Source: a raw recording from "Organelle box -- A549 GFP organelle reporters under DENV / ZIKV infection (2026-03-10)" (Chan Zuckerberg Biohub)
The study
Live A549 human lung adenocarcinoma cells, each well carrying one GFP-tagged organelle marker, were imaged in 3D every 6 hours on a spinning-disk confocal in two uninfected wells, one Dengue-infected and one Zika-infected well. With this marker there are 31 uninfected, 16 Dengue and 16 Zika fields; fields of one well may overlap and are not independent replicates.

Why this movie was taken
It is one uninfected control field (well A2), a baseline for the infected fields; it was not chosen for what it shows. Left panel: GFP-tagged H2BC21, a chromatin marker, as the archive's maximum projection, which may not span the cells' whole depth; gamma 0.7, fixed contrast, brightest parts can saturate. Right panel: label-free phase of the same field, one plane, reconstructed from brightfield. No channel reports infection. 0.353 µm per pixel. Only 4 frames, at 0, 6, 12 and 18 h after the first, so cells can move, divide or detach unseen between frames. No correction for bleaching, drift or focus was added.

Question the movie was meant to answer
Without virus, what do the number, position, shape and chromatin signal of the nuclei, and the outlines of the cells, look like at each time point, and do they change over 18 h?

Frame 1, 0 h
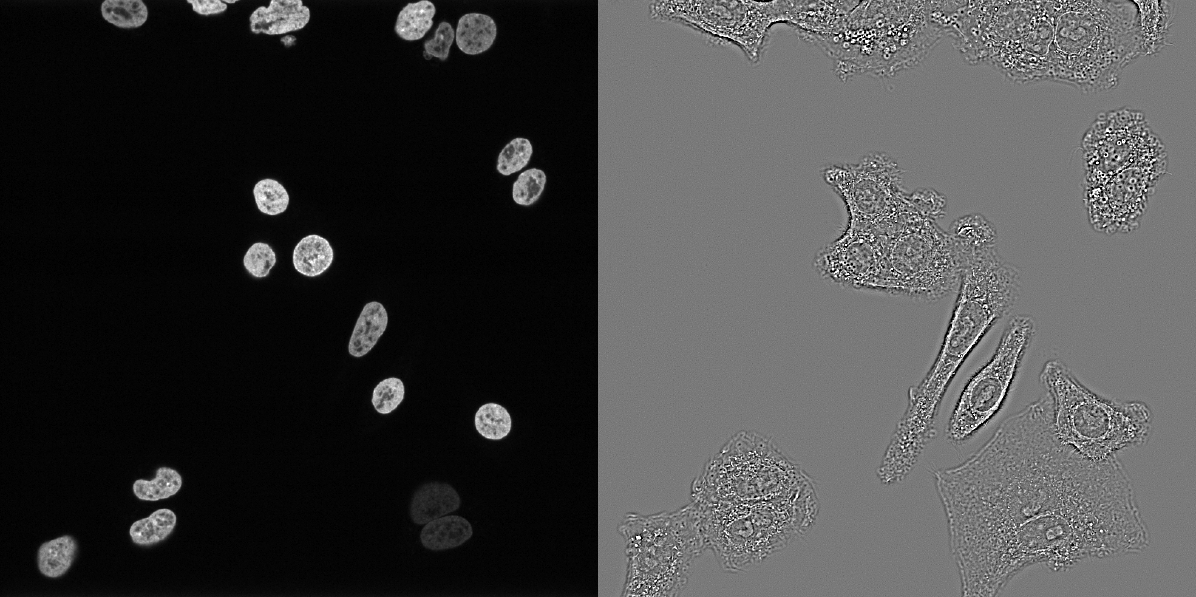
These are A549 lung adenocarcinoma cells, an epithelial line that spreads on the substrate, crawls and divides roughly once a day in culture. H2BC21 is a histone H2B that is built into nucleosomes, so its GFP tag reports where chromatin lies and how densely it is packed. It would also reveal mitosis, as compact chromosomes, or death, as shrunken, fragmented chromatin. This uninfected field sets how much nuclei and cell outlines change over 18 h without virus.

At the start the population is sparse and looks almost entirely in interphase. About 19 nuclei, some cut by the field edge, are mostly smooth ovals with mottled chromatin, and none shows condensed chromosomes. The dark gaps inside them are probably mainly nucleoli, which hold little chromatin. Cells sit in small islands or alone, ranging from a long spindle to a very broad, flat cell. That flat cell appears to hold two large nuclei, suggesting a binucleate cell. They carry only about a seventh of the typical tag brightness but are little larger than their neighbours, so thin spreading of chromatin cannot account for it; low tagged-histone expression probably does. Nuclear shape also varies: one is kidney-shaped, and in the upper island one is lobed with a small chromatin body beside it, possibly a micronucleus or debris, in a cell packed with refractile vesicles. Such irregularities are common in aneuploid cancer lines, so they exist here without infection.

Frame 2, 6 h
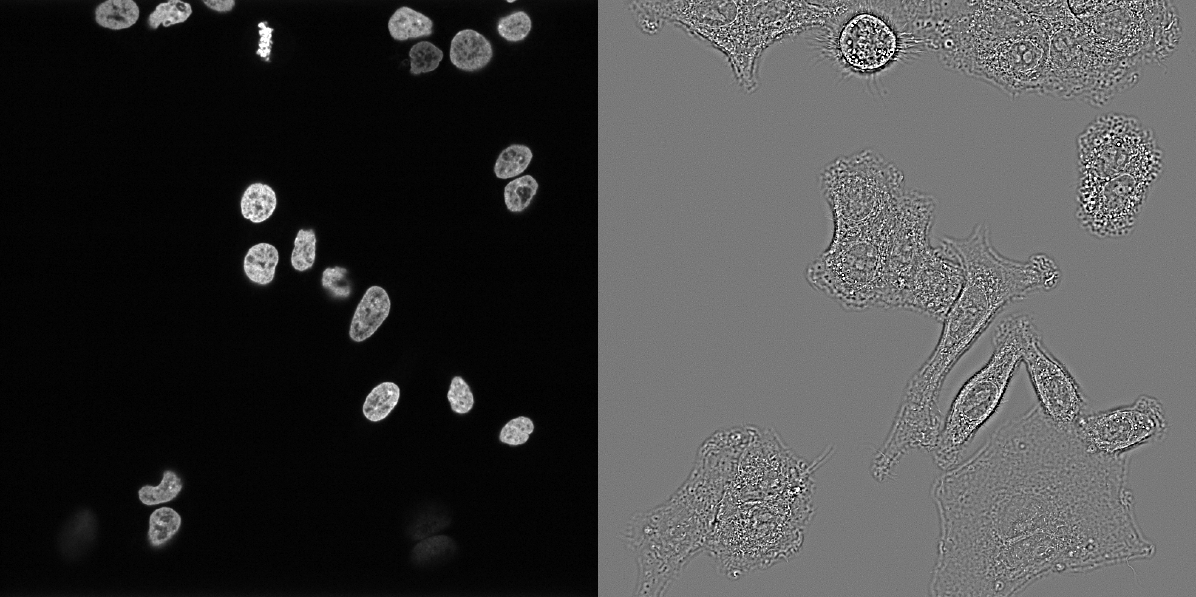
Uninfected cells are dividing, and one is caught in metaphase. In the upper sheet, where the lobed nucleus lay, chromosomes form a compact plate, probably seen edge-on, with the strongest H2BC21 signal in the field. Its cell has rounded up, leaving fine retraction fibres still anchored to the substrate. This is probably the lobed-nucleus cell, so its irregular shape may not have blocked mitotic entry.

Two other divisions probably finished unseen. In the central island, the large round nucleus appears replaced by two smaller ones, giving four nuclei instead of three. Beside the broad flat cell, one round nucleus has given way to two smaller, slightly notched nuclei in separate narrow cells, as expected of young daughters. About 23 nuclei are now visible, though some at the edge may have moved in.

The paired and kidney-shaped nuclei persist. The broad cell's nuclei and the lower-left one are fainter and blurred while their cells stay spread, so focus or projection depth is likelier than chromatin loss.

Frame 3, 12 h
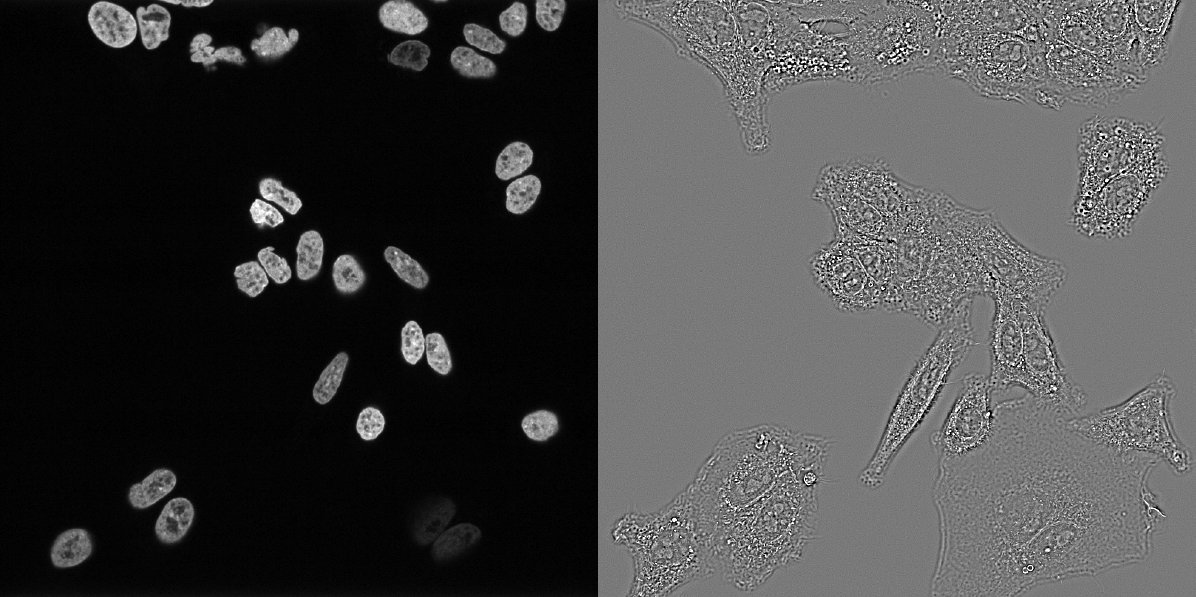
Several uninfected cells passed through mitosis and rebuilt their nuclei: about 30 nuclei are visible, up from 23, and no condensed chromosomes remain. The metaphase cell in the upper sheet has respread, and on either side of where its plate stood lie two misshapen nuclei, one in several connected lobes. They are probably its daughters, since each lies beside a cluster of refractile vesicles like the mother's; lagging or scattered chromosomes enclosed separately could produce such lobes, although segregation itself went unseen.

In the central island, each of two round nuclei has given way to a close, wrinkled pair, as expected of young daughters still expanding. The suspected daughters from the previous interval have enlarged and smoothed, supporting that reading. The long spindle cell probably divided too: two similarly dim nuclei now occupy separate cells, one in the island and one in a slim spindle. At the right of the upper sheet, a large, dim, round nucleus of about 175 µm² has been replaced by an equally dim adjacent pair of about 100–120 µm² each, another probable division. A further one probably occurred beside the broad cell, but parentage is uncertain. Six probable divisions account for most of the rise, with entry across the edge for the rest.

The lower-left nucleus is sharp and brighter again, favouring focus over chromatin loss. The broad cell's two nuclei remain faint, so low tagged-histone expression may contribute there.

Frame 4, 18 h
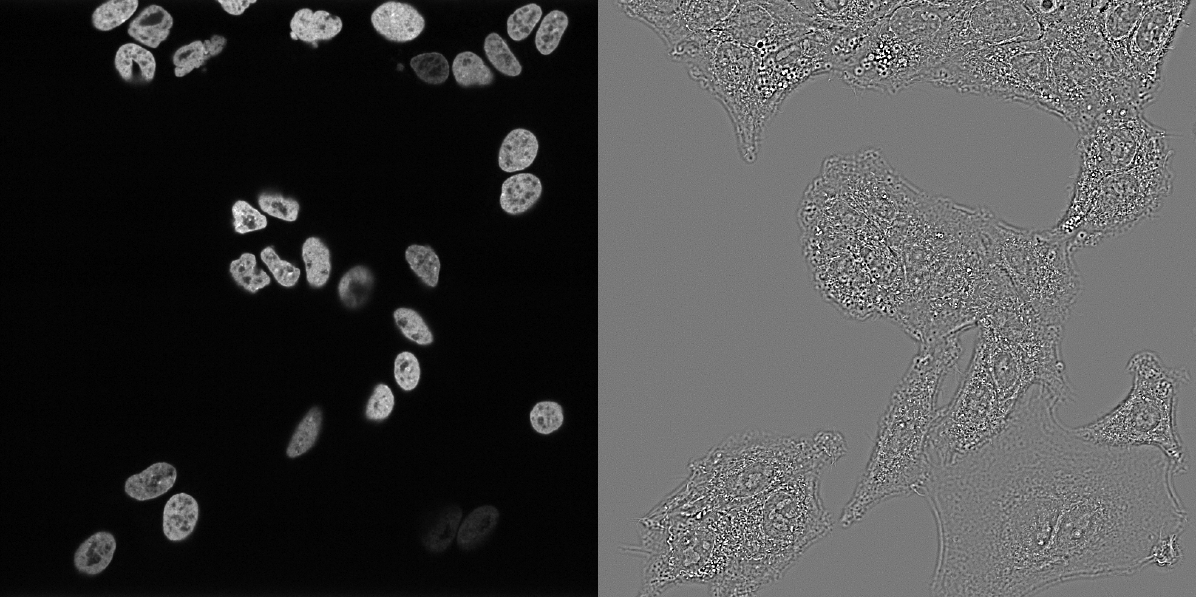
The uninfected population spent this interval mostly in interphase growth and reorganisation: about 31 nuclei are visible against 30, with no mitotic figure or clearly dying nucleus. Growth is clearest in the right-hand pair of cells, whose sharply focused nuclei have enlarged by more than a quarter, from about 130 to 165 µm², at nearly unchanged chromatin brightness, as expected of cells approaching or passing through S phase. One division probably went unseen: in the upper-left sheet a large, chromatin-rich nucleus is gone, and two smaller, similarly bright nuclei lie there, though entry across the edge is possible. One of these carries the deepest notch in the field.

Some young daughters, in the lower pair of the central island and beside the broad cell, show fewer, often larger chromatin-poor gaps, roughly two to four per nucleus instead of five to seven. Nucleoli fuse after mitosis over hours (PMC6879204), which would fit, but the count depends on contrast and focus, and the island's upper pair shows no clear drop. The island pairs have not smoothed as I expected: one nucleus is now indented, perhaps squeezed by crowding or the cytoskeleton. A dim, blurred nucleus at the island's other side is probably out of focus.

The probable daughters of the metaphase cell have moved apart and remain lobed, each still with its vesicle cluster, so this abnormal nuclear architecture persists without evident death. The right-hand pair, previously separate, now bridges the upper sheet and central island as spreading cells make contact. The faint, apparently binucleate cell persists.

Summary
A549 cells spread on the substrate, crawl, divide and join into sheets. H2BC21-GFP, carried in nucleosomes, follows their chromatin through this cycle. At 0 h about 19 nuclei, all apparently in interphase, sat in scattered islands and single cells. At 6 h one cell had rounded up in metaphase, its chromosomes compacted into a plate and its retraction fibres still holding the substrate. New close pairs of smaller nuclei elsewhere pointed to divisions finished unseen, giving about 23 nuclei. The next interval brought the largest rise: by 12 h about 30 nuclei were visible, six probable divisions explaining most of it, the metaphase cell had respread, and wrinkled pairs in the central island looked like young daughters. At 18 h there were about 31 nuclei, with one further probable division. Growth now dominated, most clearly in the right-hand pair of nuclei, which enlarged by about 40% over the movie. Some young daughters showed fewer chromatin-poor gaps, consistent with nucleolar fusion, and spreading cells linked the central island to the upper sheet. A 1.6-fold rise in 18 h fits roughly daily division, although migration across the field edge probably also contributes.

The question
The movie answers this partly. All four frames show mostly oval, mottled interphase nuclei. Counts rose from about 19 to 23, 30 and 31, with mitosis caught only at 6 h and no clear death. Nuclei shifted with their crawling cells, and misshapen ones were present throughout, most noticeably at 12 and 18 h. Chromatin signal peaked in the metaphase plate. Typical nuclear brightness dipped by about a tenth at 6 and 18 h and recovered at 12 h; three other uninfected fields, from both wells, showed lower values at the same times, so focus or acquisition is likelier than a change in chromatin. The lower-left nucleus shows how strongly focus can act, fading at 6 h and recovering by 12 h. Cell outlines changed from separate islands to more continuous sheets, and cells came to cover about 54% of the field instead of 37%. Those three fields likewise gained nuclei (1.3- to 1.7-fold) and coverage, and one from the same well held more severely multilobed nuclei, so such shapes need no virus. Six-hour gaps leave parentage uncertain, and a few fields cannot define normal variation.

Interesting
1. A lobed nucleus with a small chromatin body (0 h) probably entered metaphase (6 h) and gave lobed daughters (12–18 h). A distinctive cluster of refractile vesicles accompanies the mother, the rounded cell and both daughters, which strengthens the lineage. Recurrent chromosome missegregation could maintain this shape; in PtK1 cells, chromosomes from micronuclei often missegregate again at the next division (PMC6505630). Fairly high confidence in the lineage, low in the cause. Test: image every few minutes, then stain centromeres and lamins.

2. The very broad, apparently binucleate cell stayed faint and did not divide. Its nuclei have about a seventh of the usual brightness but are only modestly larger than average, so low transgene expression explains the faintness better than thinly spread chromatin, with focus adding to it. It could be a polyploid, arrested or senescent cell after failed cytokinesis. Confident it persisted; low confidence in arrest, since 18 h is less than one cycle. Test: DNA content, p21, EdU and total H2B staining.

3. Two late sister pairs in the central island stayed angular or indented at 18 h, whereas the earlier daughters in that island and the similarly young daughters of the spindle cell and upper-right sheet are mostly smooth ovals. Neither the island nor age alone therefore explains the shape. Local crowding, cytoskeletal force or a lineage-specific reassembly defect could. Low confidence, few cells. Test: vary density or inhibit actomyosin in lineage-tracked daughters.

